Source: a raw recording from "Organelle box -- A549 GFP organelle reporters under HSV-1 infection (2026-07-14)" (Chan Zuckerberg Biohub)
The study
Live A549 human lung adenocarcinoma cells, each well carrying one GFP-tagged organelle marker, are left uninfected or given mCherry-tagged herpes simplex virus 1 (HSV-1) at MOI 3 and imaged every 3 hours on a spinning-disk confocal.

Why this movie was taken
It is one of 32 infected fields filmed with this marker, alongside 18 uninfected control fields; it was not chosen for what it shows. Top left: GFP, listed as ATG101 (autophagosome formation sites), but the name is doubtful: the pattern matches EDC4 (P-bodies) on other plates, so lines may have been swapped. Top right: label-free phase. Bottom left: viral mCherry, which fills infected cells. Bottom right: Hoechst (DNA). Seven frames, 0 to 18 h after virus was added; 0.351 µm per pixel. GFP is a maximum projection that may not span the cells' whole depth; the other panels are single planes. Fluorescence is shown with gamma 0.7 and fixed contrast, and the brightest parts can saturate. Bleaching, drift and focus are uncorrected. Cells can move, divide or detach unseen between frames.

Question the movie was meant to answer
Do the GFP pattern, cell shape, nuclear DNA stain and viral mCherry change over 18 h after virus is added, and if so when and in which cells?

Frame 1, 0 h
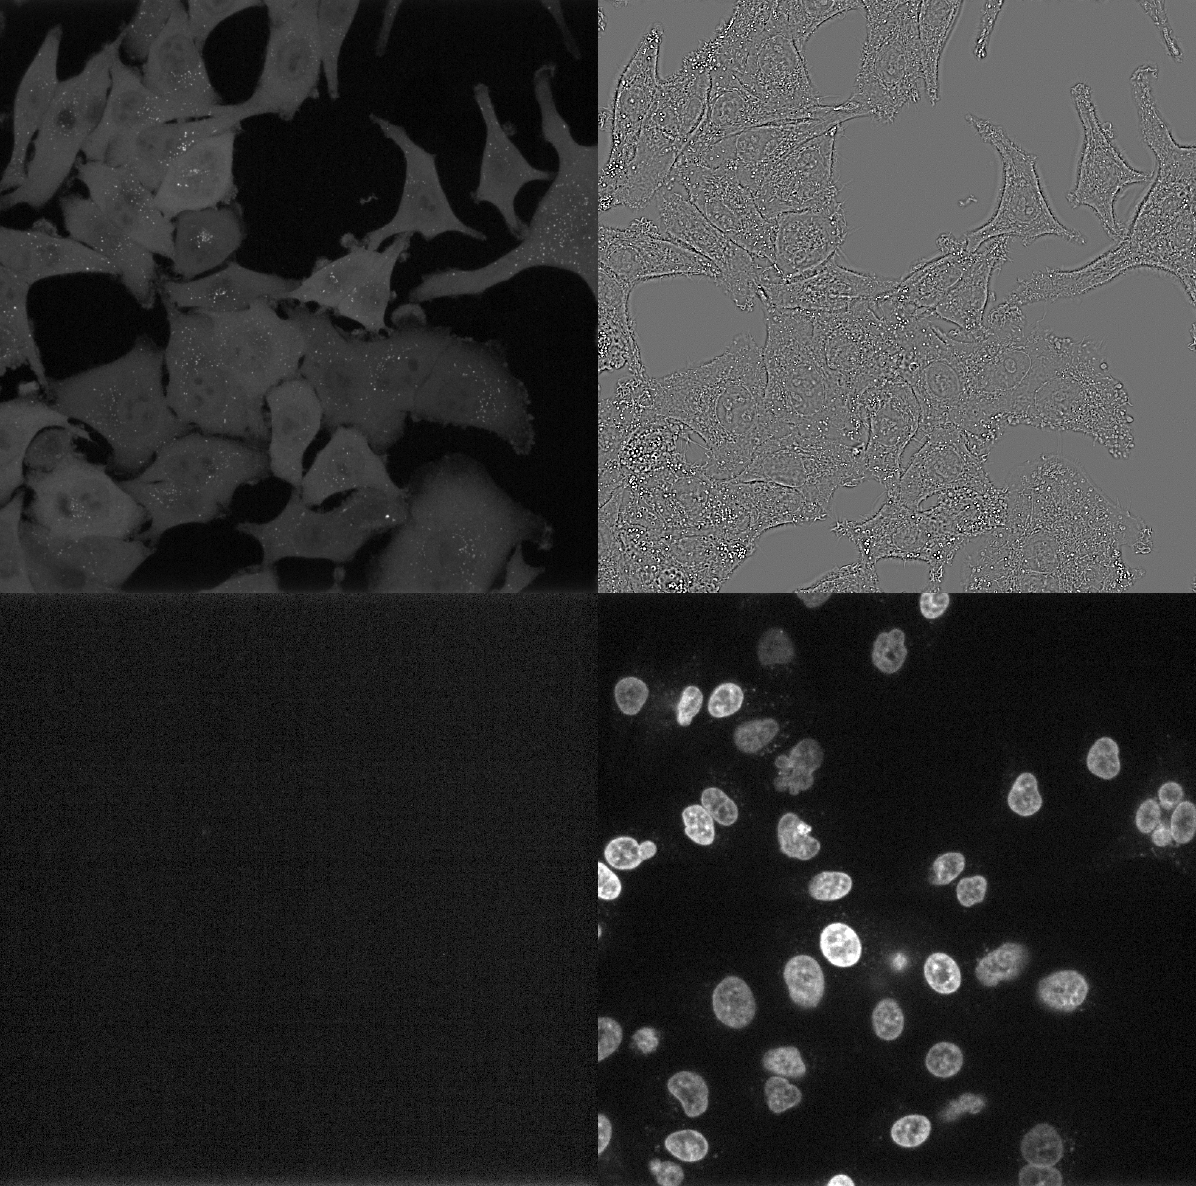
These A549 cells, derived from lung epithelium, are still in their pre-infection state: flat, well-attached islands with open gaps and long protrusions, and no viral mCherry above background. That absence is expected, because HSV-1 must enter, send its capsid along microtubules to a nuclear pore and release its DNA before viral genes can supply new mCherry. It therefore cannot show which cells have taken up virus. At MOI 3, Poisson statistics predict about 95% would receive at least one infectious particle, if the titre holds for these cells.

The GFP protein is mostly diffuse through the cytoplasm, with small puncta, scattered in some cells and clustered near the nucleus in a few; its level varies between cells. If it is ATG101, the puncta would be sites where the ULK1 complex starts autophagosomes; if EDC4, P-bodies, where mRNA is decapped and stored. HSV-1 is known to interfere with both autophagy and host mRNA turnover, so neither reading can be assumed.

Hoechst shows mostly oval nuclei with textured chromatin. Several are already lobed, and one cell holds a cluster of several nuclei, probably from faulty divisions in this cancer line, so such shapes later need not be viral. The experiment now asks whether viral replication reorganises chromatin, puncta and cell shape.

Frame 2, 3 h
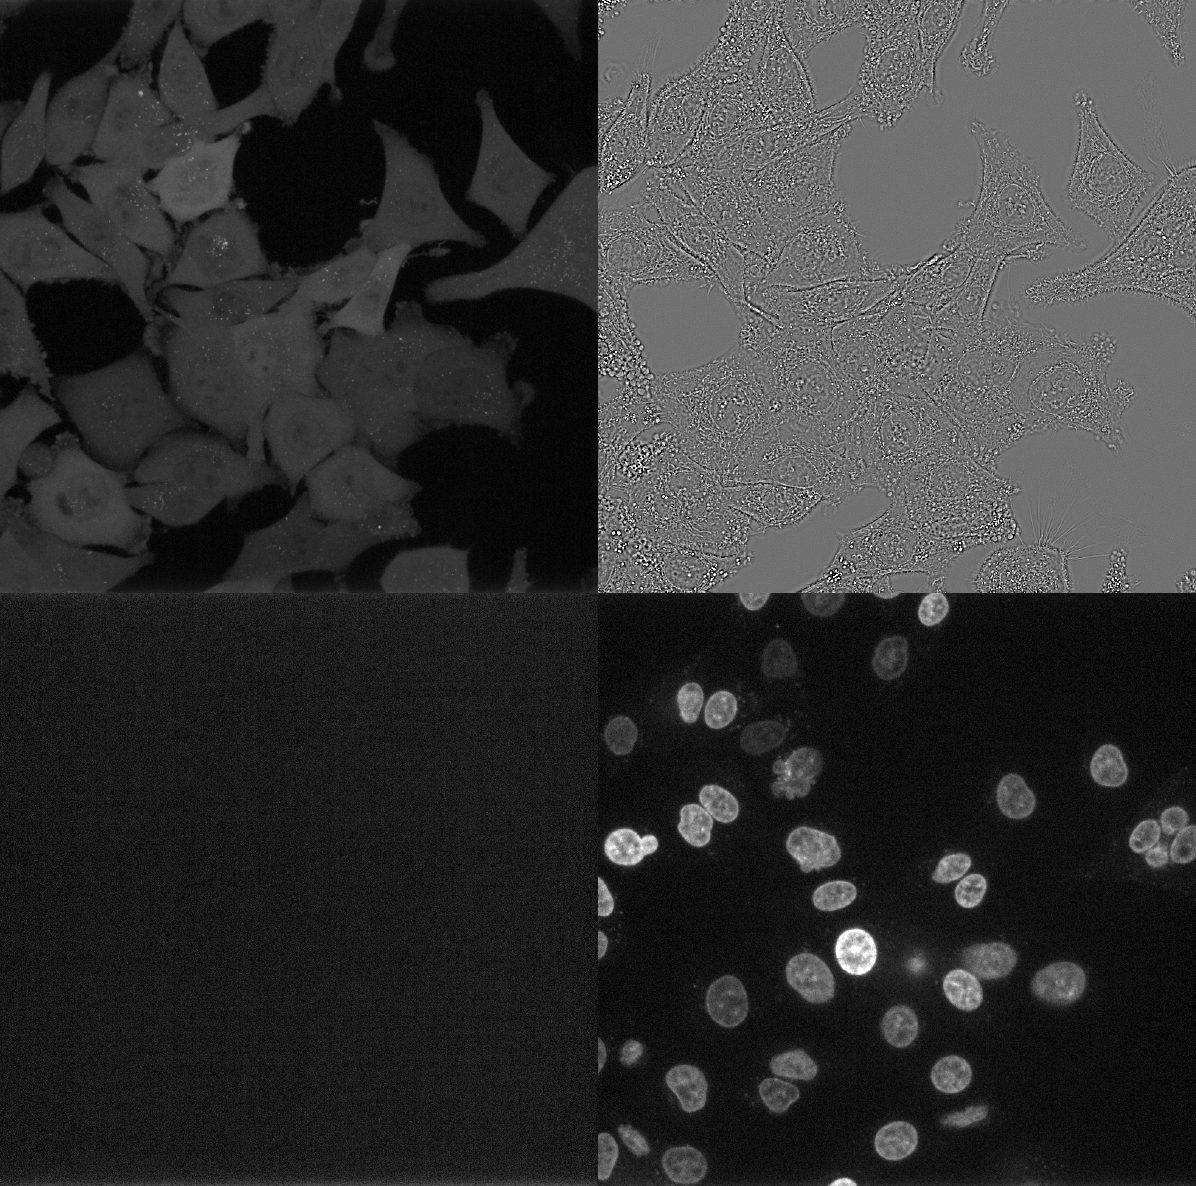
The infection is still silent at 3 h: no cell shows viral mCherry above background. HSV-1 immediate-early genes can be active by now in other cell systems, so this more likely reflects a reporter not yet made, folded or bright enough than a failure to enter.

The cells remain attached and motile. One compact cell spreads and its notched nucleus broadens, while the large cell at the lower edge pulls back, leaving thin fibres still anchored to the substrate. Such shape changes are ordinary for A549 cells.

GFP puncta are fainter or fewer in many cells, though a perinuclear cluster persists in the spreading cell. This need not be viral: puncta also fall over the same interval in two uninfected fields, steeply in one and slightly in the other. Handling, bleaching or focus is therefore a sufficient explanation, and neither P-body loss through the virion nuclease vhs nor reduced autophagosome initiation can be inferred.

Many nuclei stain less strongly with Hoechst, but that too happens without virus. Most keep their textured chromatin, with no clear viral replication compartments.

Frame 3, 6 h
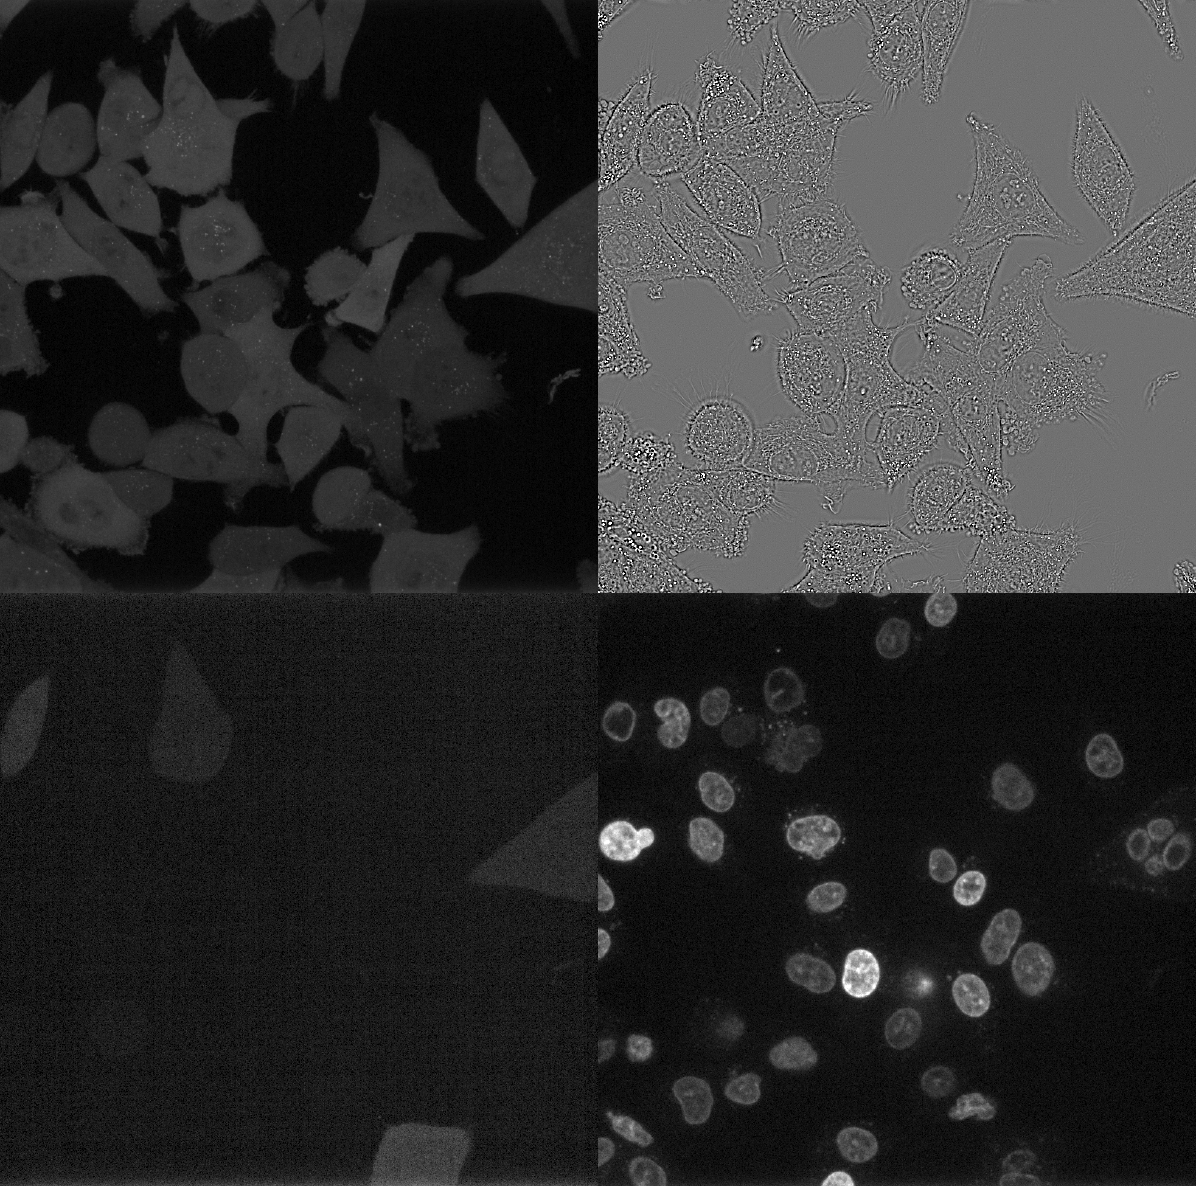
Viral gene expression has become visible, but only in a few cells: mCherry fills the spindle cell at the left edge, the pointed cell of the upper island, the large multinucleate cell and a flat cell at the lower edge, and is just detectable in a rounded lower-left cell. In the first four, Hoechst is depleted from the interior of at least some nuclei and left mainly as a rim, in several nuclei of the multinucleate cell at once. Expanding viral replication compartments are known to push host chromatin outward (PMC6832731), so these cells have probably begun replicating viral DNA. Most mCherry-negative nuclei keep their texture.

The pointed cell has probably formed by fusion. At 3 h two neighbours differed about 1.6-fold in GFP; one pointed outline now holds both nuclei, with GFP nearly level and mCherry even throughout. Mixing of their cytoplasm explains this better than overlap, though the merger itself was not seen.

The island loosens as cells retract, leaving fibres, and several round up, mostly without clear mCherry. Two uninfected fields instead keep spreading, which favours an effect of infection over imaging stress. GFP puncta persist in the pointed and multinucleate cells, so early infection does not remove them wholesale.

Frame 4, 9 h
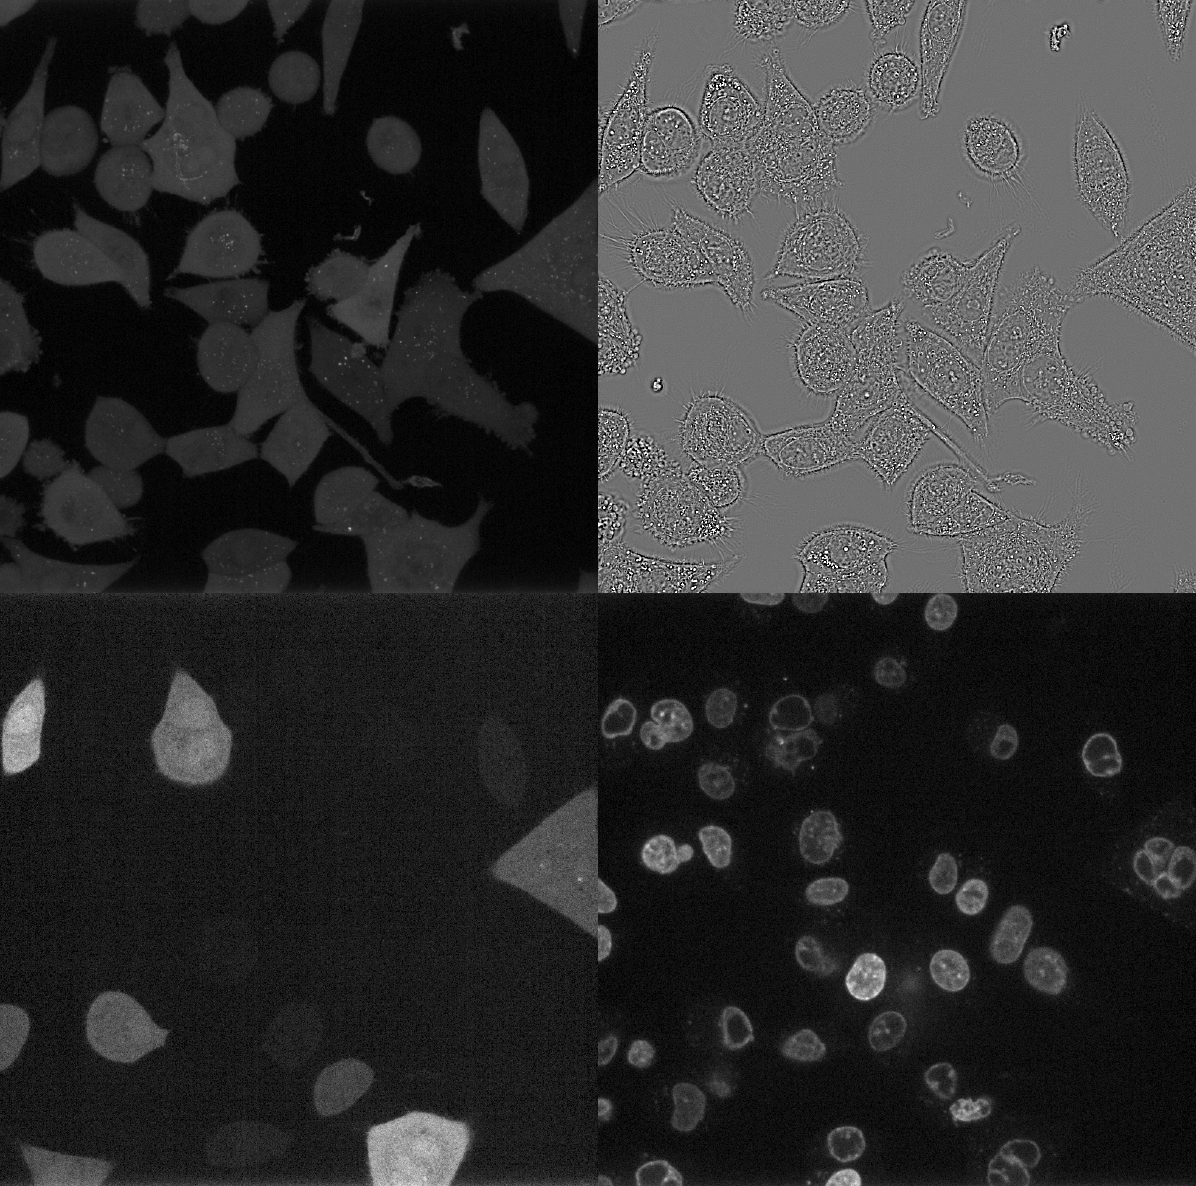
Infection is now amplifying and becoming visible in a second group of cells. In the cells already positive at 6 h, mCherry has risen strongly, including the rounded lower-left cell that was then barely detectable, so viral expression continues while they stay attached. A cell near the lower edge that had rounded without clear signal by 6 h has switched on mCherry, and the formerly triangular cell at upper right has rounded with only a trace of signal. Its shrunken nucleus already has a Hoechst-poor hollow. Rounding can therefore precede substantial reporter and is probably an early infection effect here; uninfected fields show no comparable wave of rounding.

The right-hand spindle cell is informative: its nucleus has gone from textured to rim-stained while mCherry is only just detectable. Its chromatin was therefore probably displaced by replication compartments before much reporter accumulated. The staggered onset probably reflects differences in entry time, viral dose and cell state; in Vero cells reporter onset also varied by more than 3 h (PMC5671993).

The pointed cell now holds bright, curved GFP structures near its two nuclei, and puncta persist in the multinucleate cell. Neither P-bodies nor autophagosome sites would normally look curved, so aggregation or remodelled membrane is possible.

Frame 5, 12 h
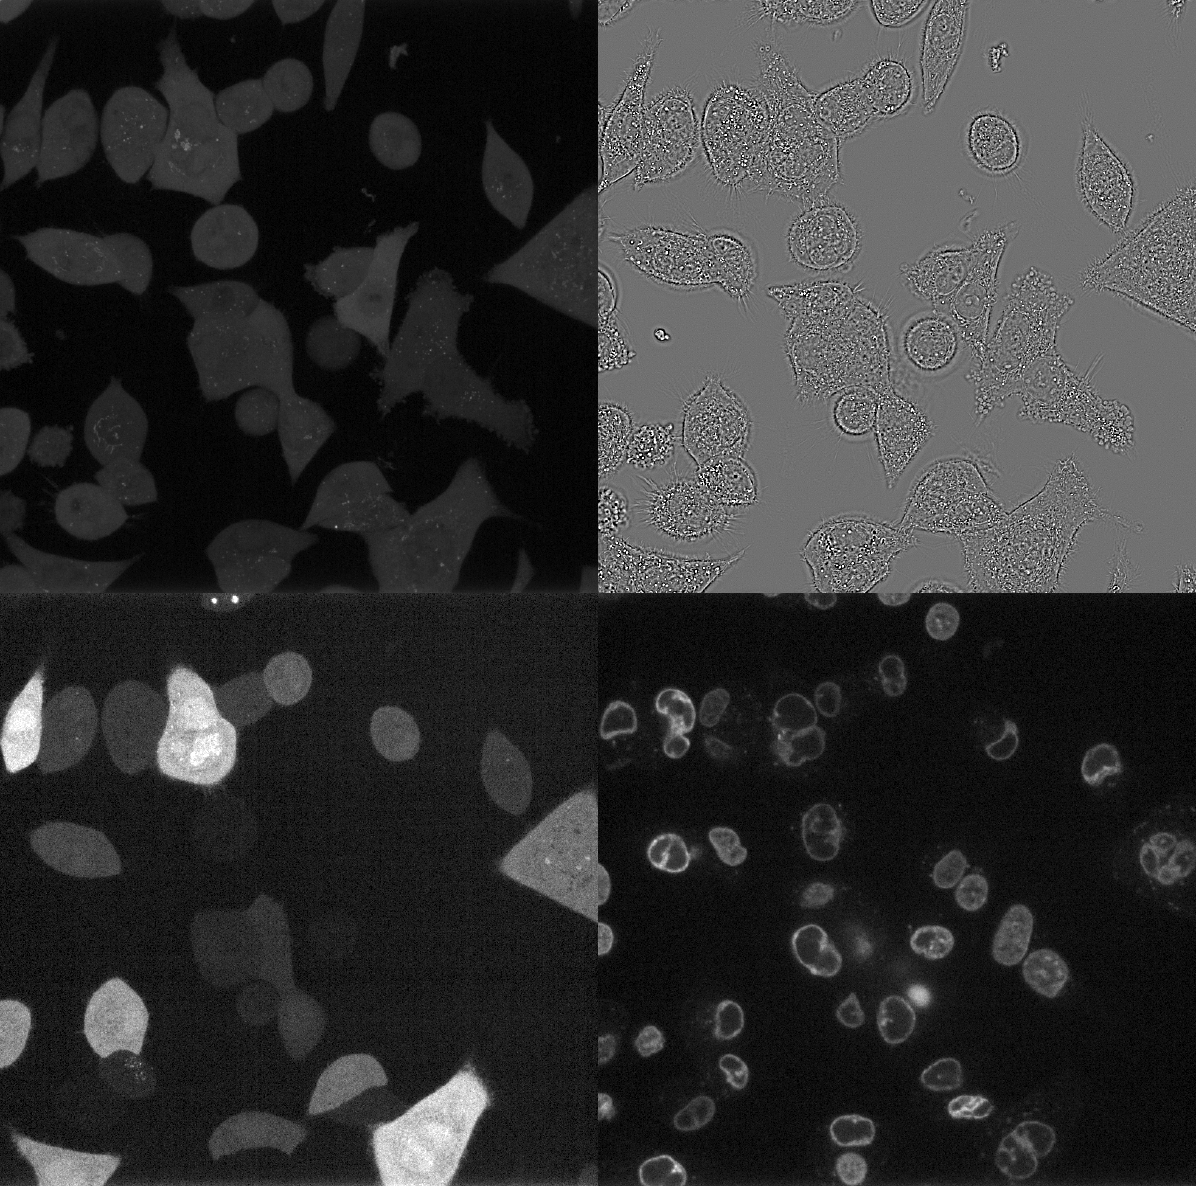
Infection has spread from a minority of cells to most of the field. Newly positive cells are dim while the earliest, including the pointed cell, have brightened greatly. Since first progeny would need several more hours to enter and make visible mCherry, these are probably slow primary infections rather than a second round.

The formerly triangular, rounded cell now has clear mCherry and a crescent of marginal chromatin, so early infection explains its rounding better than stress. Another central cell has just rounded with barely detectable mCherry. In the spindle cell on the left, chromatin has moved from textured to rim-like as mCherry appeared, consistent with expanding replication compartments.

Curved GFP strands have appeared in a strongly positive lower-left cell and also in the left spindle, whose mCherry is only about a third as bright. They therefore accompany infection without requiring a high reporter level; two uninfected fields show no comparable strands. In the upper island, two rounded neighbours now share one outline containing two nuclei, with even mCherry: fusion or overlap. The two abutting spread cells at right remain mCherry-negative with textured nuclei, so they are uninfected or still delayed.

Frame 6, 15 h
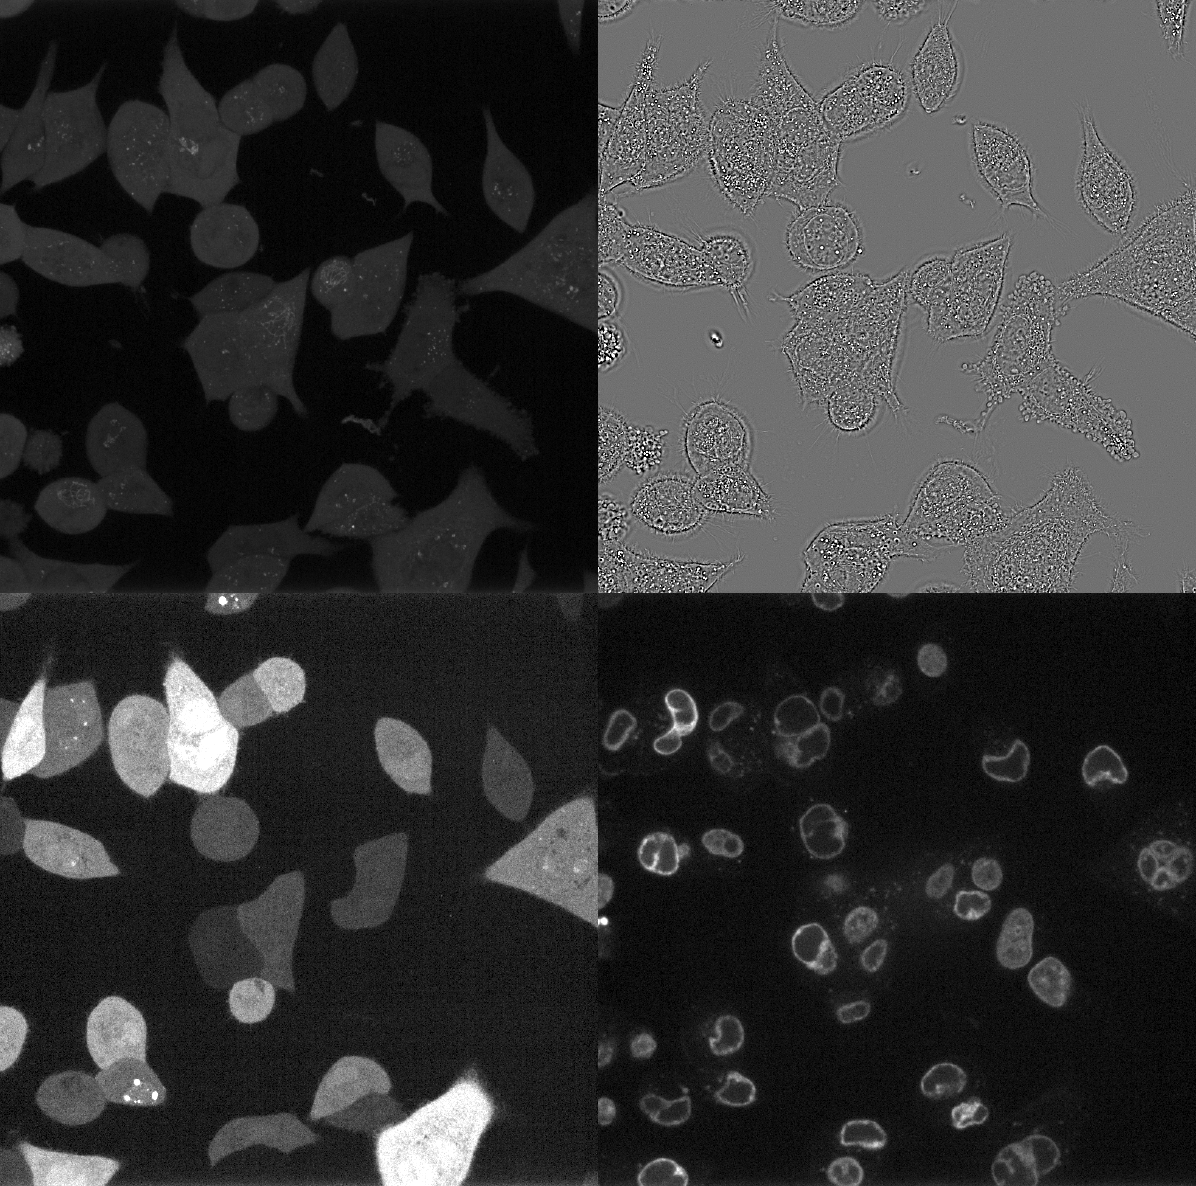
Infection is deepening, and two cells in the centre have probably fused. At 12 h a bright-GFP, mCherry-negative cell touched a dim-GFP round cell with a trace of mCherry. Now one bean-shaped cell holds their two nuclei, one textured and one rim-stained, with even, intermediate GFP and even mCherry. Cytoplasmic mixing fits this better than overlap, and would bring viral products to a nucleus not yet visibly altered.

mCherry rises steeply in the oval cell beside the pointed one and in the round cell under the upper island, whose nucleus is largely emptied to a rim. A round cell below the central group is also bright, but its diamond-shaped neighbour is no longer distinct, so its identity is uncertain. The formerly triangular cell has re-spread into a spindle despite rising mCherry and marginal chromatin; rounding is not one-way. The two spread cells at right stay mCherry-negative with textured nuclei.

Curved GFP strands appear in the central group and a lower-left cell, and densest in the round cell beside the bean-shaped one, which has no clear mCherry. They can therefore precede visible reporter. mCherry foci have coarsened in a neighbouring lower-left cell, perhaps by aggregation. In the upper island, the adjoining pair keeps a sharp mCherry step and has probably not fused.

